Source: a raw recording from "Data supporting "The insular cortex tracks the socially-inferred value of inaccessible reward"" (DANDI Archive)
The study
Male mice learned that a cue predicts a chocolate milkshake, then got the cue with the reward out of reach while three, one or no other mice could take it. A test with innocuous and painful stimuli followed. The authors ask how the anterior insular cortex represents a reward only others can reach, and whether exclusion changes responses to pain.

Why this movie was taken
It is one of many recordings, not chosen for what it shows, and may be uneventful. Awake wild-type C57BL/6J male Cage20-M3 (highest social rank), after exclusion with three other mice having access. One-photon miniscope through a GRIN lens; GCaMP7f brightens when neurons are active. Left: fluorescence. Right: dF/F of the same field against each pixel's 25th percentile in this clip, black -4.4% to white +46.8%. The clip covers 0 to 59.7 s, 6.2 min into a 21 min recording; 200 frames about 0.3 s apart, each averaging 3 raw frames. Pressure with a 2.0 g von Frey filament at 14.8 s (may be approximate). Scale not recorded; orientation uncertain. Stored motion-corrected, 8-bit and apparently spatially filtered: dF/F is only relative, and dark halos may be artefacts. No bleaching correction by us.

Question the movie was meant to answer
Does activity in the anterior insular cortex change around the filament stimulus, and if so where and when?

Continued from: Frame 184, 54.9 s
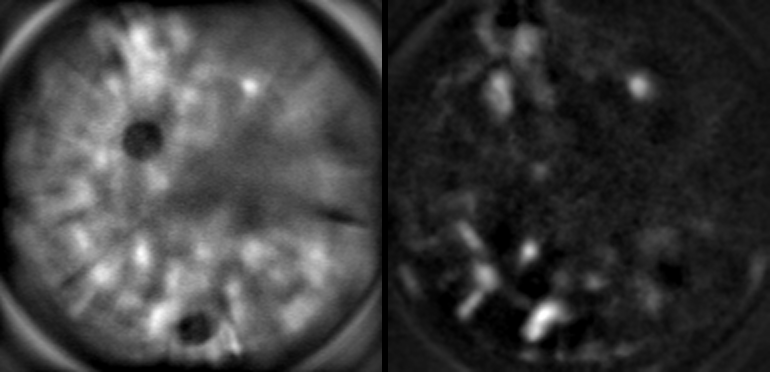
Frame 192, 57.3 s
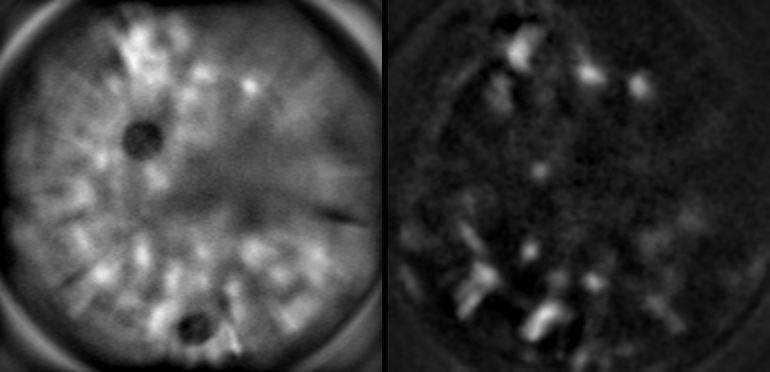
Several insular neurons become active within about 2 s, 40 to 42 s after the listed touch. Between the bright cluster and the long-active opposite-side neuron, a faint streak at 55.2 s becomes clear by 55.8 s and climbs into a compact spot by 57.0 to 57.3 s, also brighter in raw fluorescence. It lies where one of the paired sources lit near 31 s, so the same neuron has probably fired again, with repeated spiking loading calcium faster than it clears. The faint tail may be a process, a second cell or out-of-focus light.

In the bright cluster, a spot just inward of the long-active source jumps by 55.8 to 56.1 s and then holds. Its centre lies about half a spot's width away while the long-active source itself hardly changes, so this is probably a neighbouring neuron. The pair nearer the dark spot fades together. The small central source peaks around the same time and then dims slightly. Toward the lower dark spot, one compact source strengthens late, while an oblique one to its far side peaks at 55.5 s and weakens.

More sources switch on around 55 s than chance timing predicts, so shared input is plausible, though faint arcs show slight tissue shift. Rises like this also occurred before the touch, so no filament response is identifiable.

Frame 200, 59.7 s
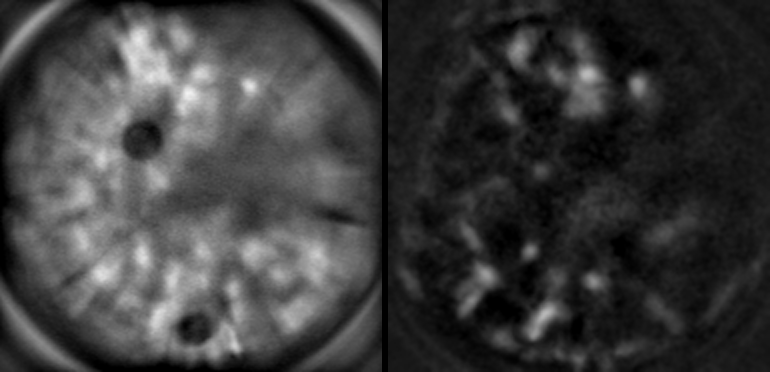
Insular activity spreads beside the neuron that switched on at 55.8 s, now about 43 to 45 s after the listed touch. That compact cell stays bright while a broad, soft-edged signal builds next to it, toward the field centre, from 58.2 s to 59.4 s and then holds. Raw fluorescence brightens there too, so deeper neurons, overlapping cells or neuropil probably became active. A small source toward the bright cluster emerges by 58.2 s, then reshapes, perhaps as a second cell joins.

In the pair near the upper dark spot, one end fades as the other becomes compact by 58.8 s, again favouring separate neurons. The bright-cluster source that jumped near 56 s dims, probably as firing tapers or calcium clears. Growing faint arcs and streaks near the edge suggest slight tissue shift.

Across the minute, small groups of neurons took turns, some of them firing both before and long after the touch, with loosely coordinated rises near 11, 20, 27, 31, 40 and 55 s. New onsets in the 2 s after the touch were no more frequent than in other windows, so this single trial shows no clear filament response, though a weak or sparse one cannot be excluded.

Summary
The anterior insula receives input about taste, body state and pain. Its neurons fire, calcium enters through voltage-gated channels, and GCaMP7f reports this as a delayed, outlasting signal. Throughout this minute, small groups of neurons, with deeper cells or neuropil, took turns being active. Sources were already lit at 0 s, and one soma-sized neuron switched on by 3.9 s; its spot lit again near 27 and 53 s. Several rose together from about 11 to 13 s, before the listed touch at 14.8 s, and were fading when it came. Two sources rose at 15.9 to 16.8 s, and a looser group followed at 18.6 to 22.5 s. More sources rose near 27 s, and near 31 s, when a broad signal near the centre also began to build; it broke up by 38.1 s. A bright-cluster signal reached the top of the scale at 40.8 s, probably as a neighbouring neuron joined, and stayed there past 45.3 s. One source beside the lower dark spot stayed strong from about 32 s to beyond 52 s. Another cluster of onsets came near 55 s. Whole-field displacement never exceeded about 2% of a soma-sized spot's width, so it can explain faint edges and arcs but not the strong sources; dark patches beside bright sources are mostly filtering.

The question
The movie answers this partly. Activity does change around the touch, but not in a way that can be assigned to it. No field-wide response appears by 16.8 s: new onsets in the 2 s after touch are about average for the clip, and the active area falls from about 6% of the field at 12.6 s to under 3% near 18.6 s. One edge source re-brightens at 14.4 to 15.3 s, a small source at the bright cluster's margin is visible by 15.9 s, and one outside the upper dark spot by 16.8 s. At 20 to 22.5 s more neurons join, first around the bright cluster and upper dark spot, then on both sides of the field, and the active area doubles to about 7%. These are the best candidates for a sparse or delayed response, perhaps through withdrawal or arousal. However, similar rises occur before the touch and long after it, and three comparison clips (light touch in the same mouse, the same filament and a pinprick in other mice) show no consistent rise at either delay. One trial with approximate timing and no behaviour record cannot exclude a weak response.

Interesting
Signals fade very slowly. Across 34 sources the half-decay time has a median of 6.3 s, and 5 to 7.5 s in the three other clips, against a median near 0.1 s for jGCaMP7f after a visual stimulus in mouse visual cortex [PMC10060165]. Because nearly every source does this, slow fading alone does not show persistent firing; slow calcium clearance, calcium buffering by the sensor, tapering firing or background could all contribute. Better evidence for continued firing is the source beside the lower dark spot, which rises again near 37 and 44.5 s from an already high level. I am confident of the slow decay, less so of its cause. Electrophysiology with imaging, and comparison of different expression levels, would test it.

Loosely coordinated rises recur at irregular intervals, near 11, 20, 27, 31, 40 and 55 s. They could follow arousal, breathing or movement. In each, 9 to 11 sources switch on within 1.5 s, where time-shuffled traces give about 4, but no single rise exceeds the largest expected in a whole shuffled minute. My confidence is moderate. Synchronised video, pupil and respiration recordings would test it.

The same neurons seem to be reused. Spots lit before the touch light again with closely matching outlines: the rim neuron at 1.2 and 11 s, an opposite-side one at 13 and 42.6 s, and the 3.9 s neuron at 53 s. The neuron that lit just after the touch fired again at 21 s. I am fairly confident these are the same sources. Cell extraction over the whole recording, comparing many touches, would show whether any of them prefers the filament.

The broad central signal seen at 32.7 s splits into separate remnants by 38.1 s. It may combine deeper cells and neuropil receiving shared input, with glia possible only if they express the sensor. I am fairly sure it is not one in-focus cell, but unsure of its source. Two-photon imaging with soma-targeted or axonal GCaMP would distinguish these.

